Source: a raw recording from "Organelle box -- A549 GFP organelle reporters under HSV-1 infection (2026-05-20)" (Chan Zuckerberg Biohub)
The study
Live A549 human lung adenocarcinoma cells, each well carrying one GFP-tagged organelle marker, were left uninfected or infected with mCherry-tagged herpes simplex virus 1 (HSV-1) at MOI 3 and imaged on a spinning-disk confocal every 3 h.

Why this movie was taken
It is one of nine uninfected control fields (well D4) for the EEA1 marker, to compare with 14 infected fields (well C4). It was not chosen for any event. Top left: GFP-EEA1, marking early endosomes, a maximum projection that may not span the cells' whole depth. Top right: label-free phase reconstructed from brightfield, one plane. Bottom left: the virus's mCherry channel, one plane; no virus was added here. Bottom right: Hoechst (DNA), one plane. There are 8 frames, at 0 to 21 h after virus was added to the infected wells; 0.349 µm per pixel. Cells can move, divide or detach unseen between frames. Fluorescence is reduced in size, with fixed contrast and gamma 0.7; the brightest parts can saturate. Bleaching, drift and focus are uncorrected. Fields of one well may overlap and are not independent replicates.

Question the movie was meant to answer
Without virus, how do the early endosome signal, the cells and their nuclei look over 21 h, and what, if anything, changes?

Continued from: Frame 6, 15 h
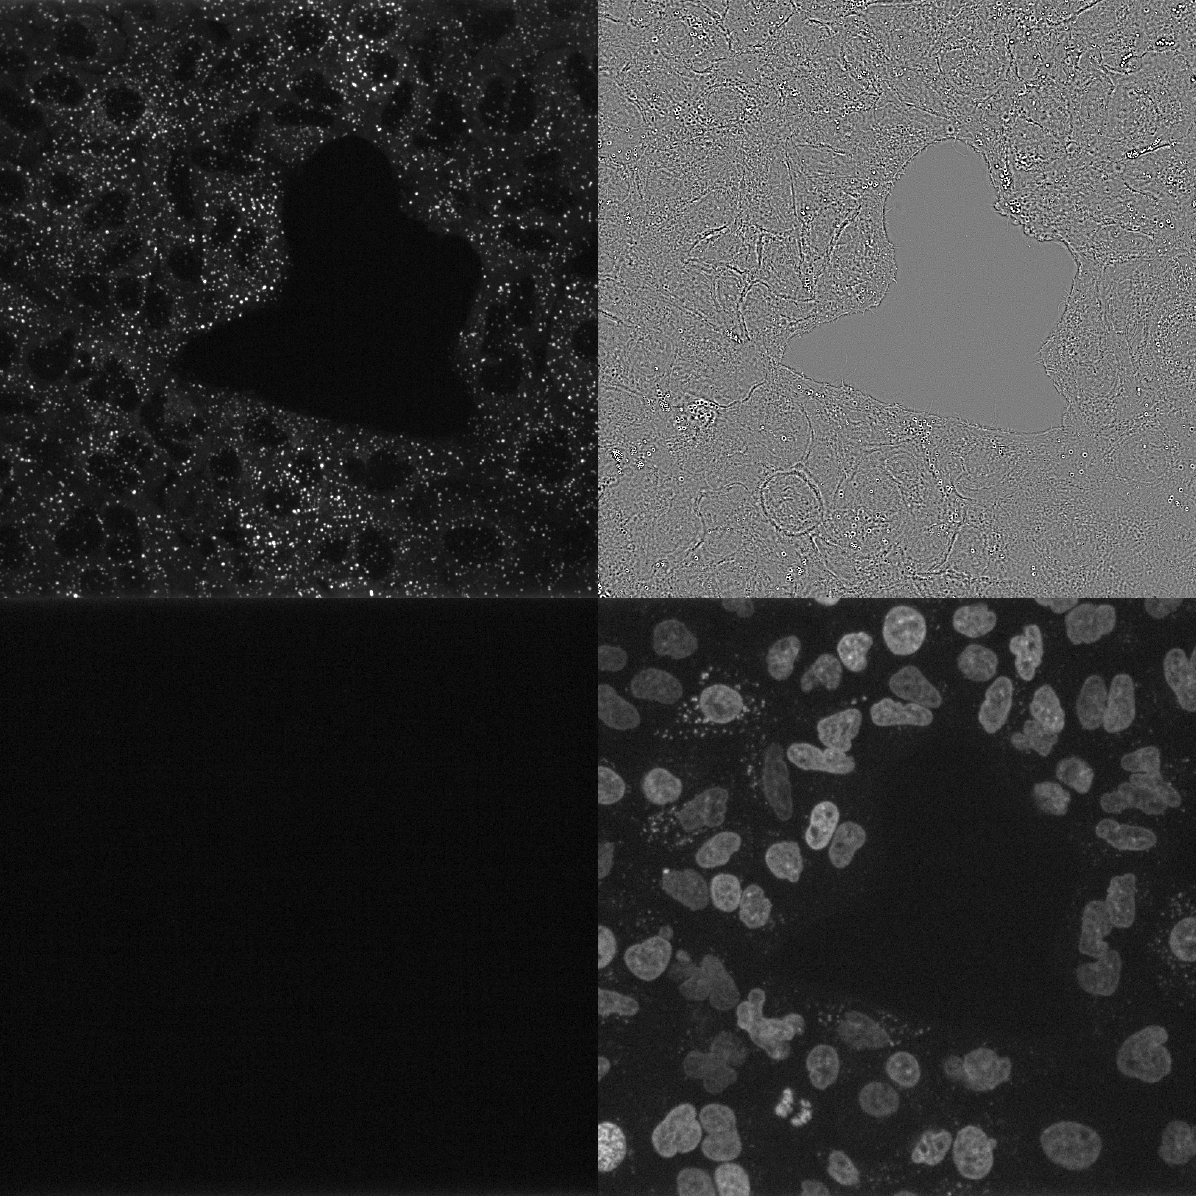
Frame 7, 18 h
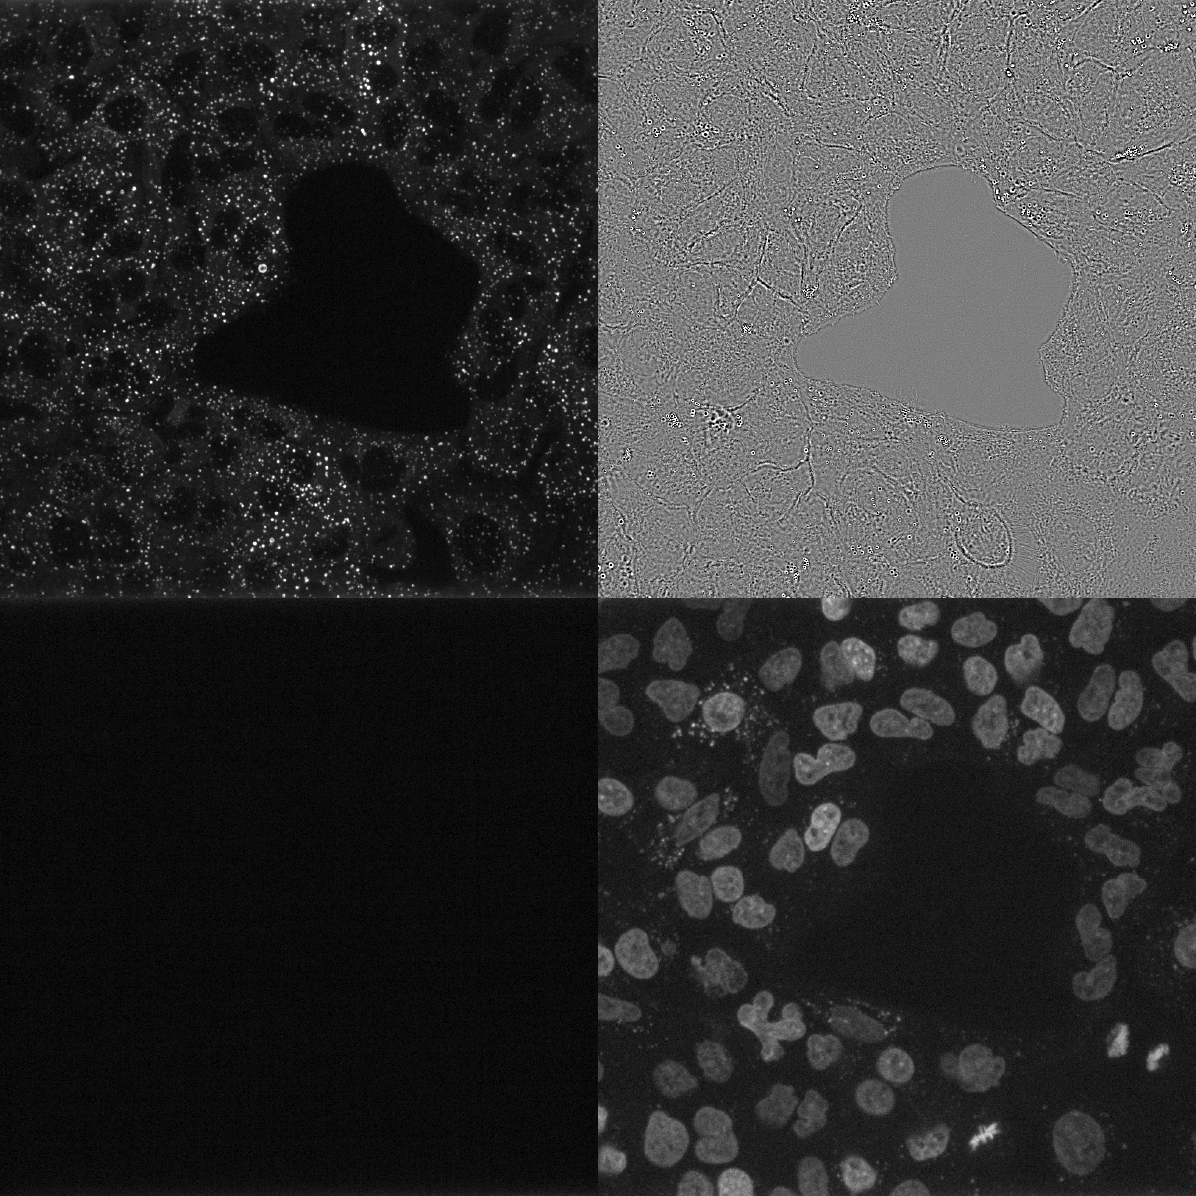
The sheet is still dividing after 18 h, so growth has not visibly stopped. Near the bottom, the prometaphase cell has probably finished mitosis: two decondensed nuclei and EEA1-free holes replace its clumped chromosomes. A large bright nucleus near the top has become a close pair. Two interphase nuclei at lower right have entered mitosis: one is now a narrow chromosome plate in a rounded cell, consistent with metaphase, and the other two separated compact masses, consistent with late anaphase or telophase. EEA1-poor patches beside them may be spaces left by rounding, or thin neighbours.

Cells have advanced into the gap's upper tip and left inlet and straightened its upper-right edge, while the lower margin barely moved, so closure continues unevenly, probably through local protrusion and edge tension.

Early endosomes remain discrete and dispersed. One new EEA1 ring beside the gap could be an enlarged endosome or out-of-focus debris. Perinuclear Hoechst puncta persist, and mCherry stays absent.

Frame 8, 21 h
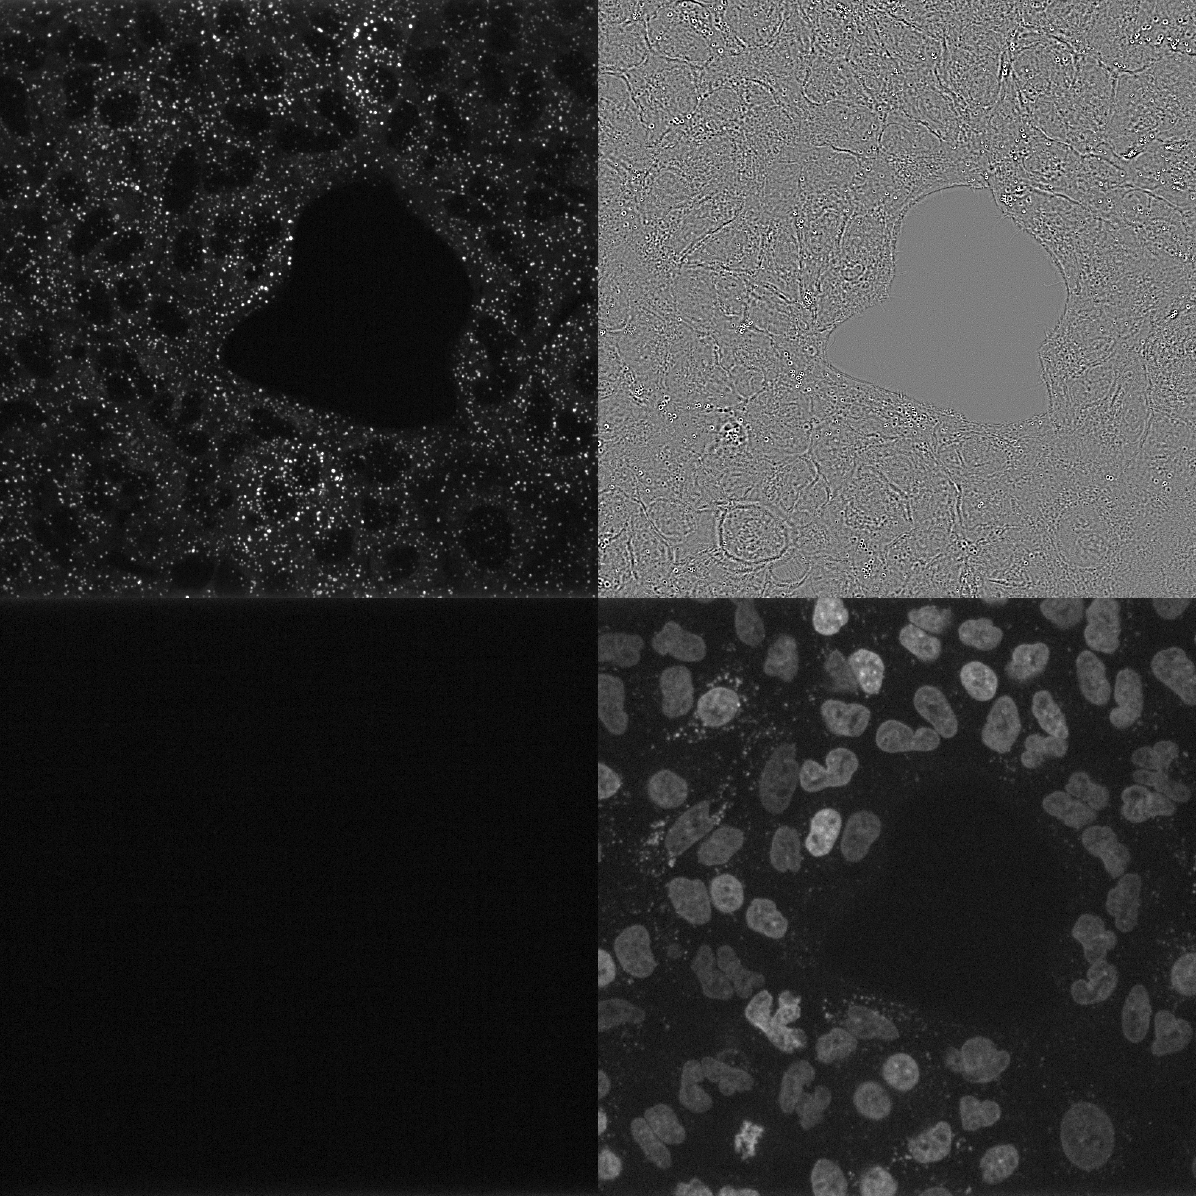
The sheet is still cycling at 21 h, without virus. At lower right, the metaphase plate and the anaphase pair have each given way to two decondensed nuclei. The EEA1-poor patches beside them have filled with haze and puncta, favouring respreading into space left by mitotic rounding. At lower left, an interphase nucleus has become clumped chromosomes in a rounded cell, probably prometaphase. A nearby large nucleus has become a close pair, probably daughters. The three-lobed nucleus below the gap's left end is brighter and coarser, perhaps early prophase, though focus could contribute.

Cells have advanced mainly into the gap's left inlet and upper tip, with smaller gains on the right, and the gap lost about 15% of its area, the fastest loss since 6 h, probably by spreading and crowding from division.

Early endosomes remain discrete and dispersed, with density and brightness essentially unchanged since 18 h. The EEA1 ring beside the gap is gone, but an EEA1-poor round void about 5 µm wide, with a circular outline in phase, now lies almost where it was. The ring may have been a large endocytic vacuole that lost EEA1 as it matured, as virus-containing macropinosomes in HeLa cells pass from early to late markers (PMC4973667); identity across 3 h is unproven. With mCherry still absent, irregular nuclei, mitotic chromatin and EEA1 brightness differences form this control's baseline.

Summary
These A549 cells keep their early endosomes while the sheet divides and spreads. EEA1 is known to tether early endosomes for fusion; here GFP-EEA1 marked many separate, dispersed puncta from 0 to 21 h, including in mitotic cells, over cytosolic haze that interphase nuclei excluded. Puncta density held at about 66–72 per 1000 µm² of cell area.

Division continued throughout. Condensed figures at 0, 6, 9, 12, 15 and 18 h were mostly followed 3 h later by decondensed nuclear pairs; a probable prometaphase cell remained at 21 h. EEA1-free holes disappeared in mitosis and returned in daughters, consistent with envelope breakdown and rebuilding. Nuclei rose from about 50 to about 80 by eye, although cells entering the field may contribute.

From 0 to 6 h, the nearly isolated cell joined its neighbours and cells bridged nearby clefts; side gaps largely filled by 12 h. The main gap shrank throughout: it lost about 18% of its area from 6 to 15 h and about 36% from 6 to 21 h, fastest in the last interval, probably through spreading and crowding. It never closed.

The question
Without virus, early endosomes stayed numerous, discrete and dispersed, with no lasting collapse or clustering; the clump at 9 h and the ring at 18 h were each seen in one frame only. The haze dimmed by about a fifth, mostly by 9 h, and similarly in two sister control fields, so bleaching or focus is likely. Cells divided and became more crowded. Nuclei were often lobed from the start, and their Hoechst signal roughly halved, which bleaching, dye dilution or focus could explain. Virus signal stayed absent. The movie answers the question clearly for overall appearance (compare 0, 12 and 21 h), division (6, 15 and 21 h) and spreading (0, 6 and 21 h). It answers only partly for EEA1 amount or endosome size, because projection, bleaching and 3 h sampling limit measurement. One field cannot show well-to-well variation or a viral effect.

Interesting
1. The upper-left nucleus surrounded by Hoechst puncta stays single while neighbours divide. Its puncta are already visible at 0 h and brighten from 15 h while nuclear Hoechst falls. They could mark lysosomal dye or autofluorescence in a slow-cycling cell; confidence is low for any link to cycling. Test with LysoTracker, unstained controls and an FUCCI cell-cycle reporter.

2. Puncta-rich areas persist near the top and below the gap from 0 to 21 h. The top cell probably divided between 12 and 15 h, and bright puncta then surrounded both likely daughters, so the trait may be inherited through GFP-EEA1 expression or shared endosomes. I am fairly sure of persistence, less of lineage. Test with frequent tracking, endogenous EEA1 staining and transferrin uptake.

3. The gap loses roughly 5–9% of its area every 3 h from 6 to 18 h, then about 15%, yet the advancing places change: the upper tip at 6–9 and 15–18 h, nearly all edges at 12–15 h. In other epithelia, cells crawl at convex edges and use purse-string contraction at concave ones (PMC12527913); either, or crowding, could act here. The pattern is clear, the cause is not. Test with actin and myosin imaging, myosin inhibition and a division block.

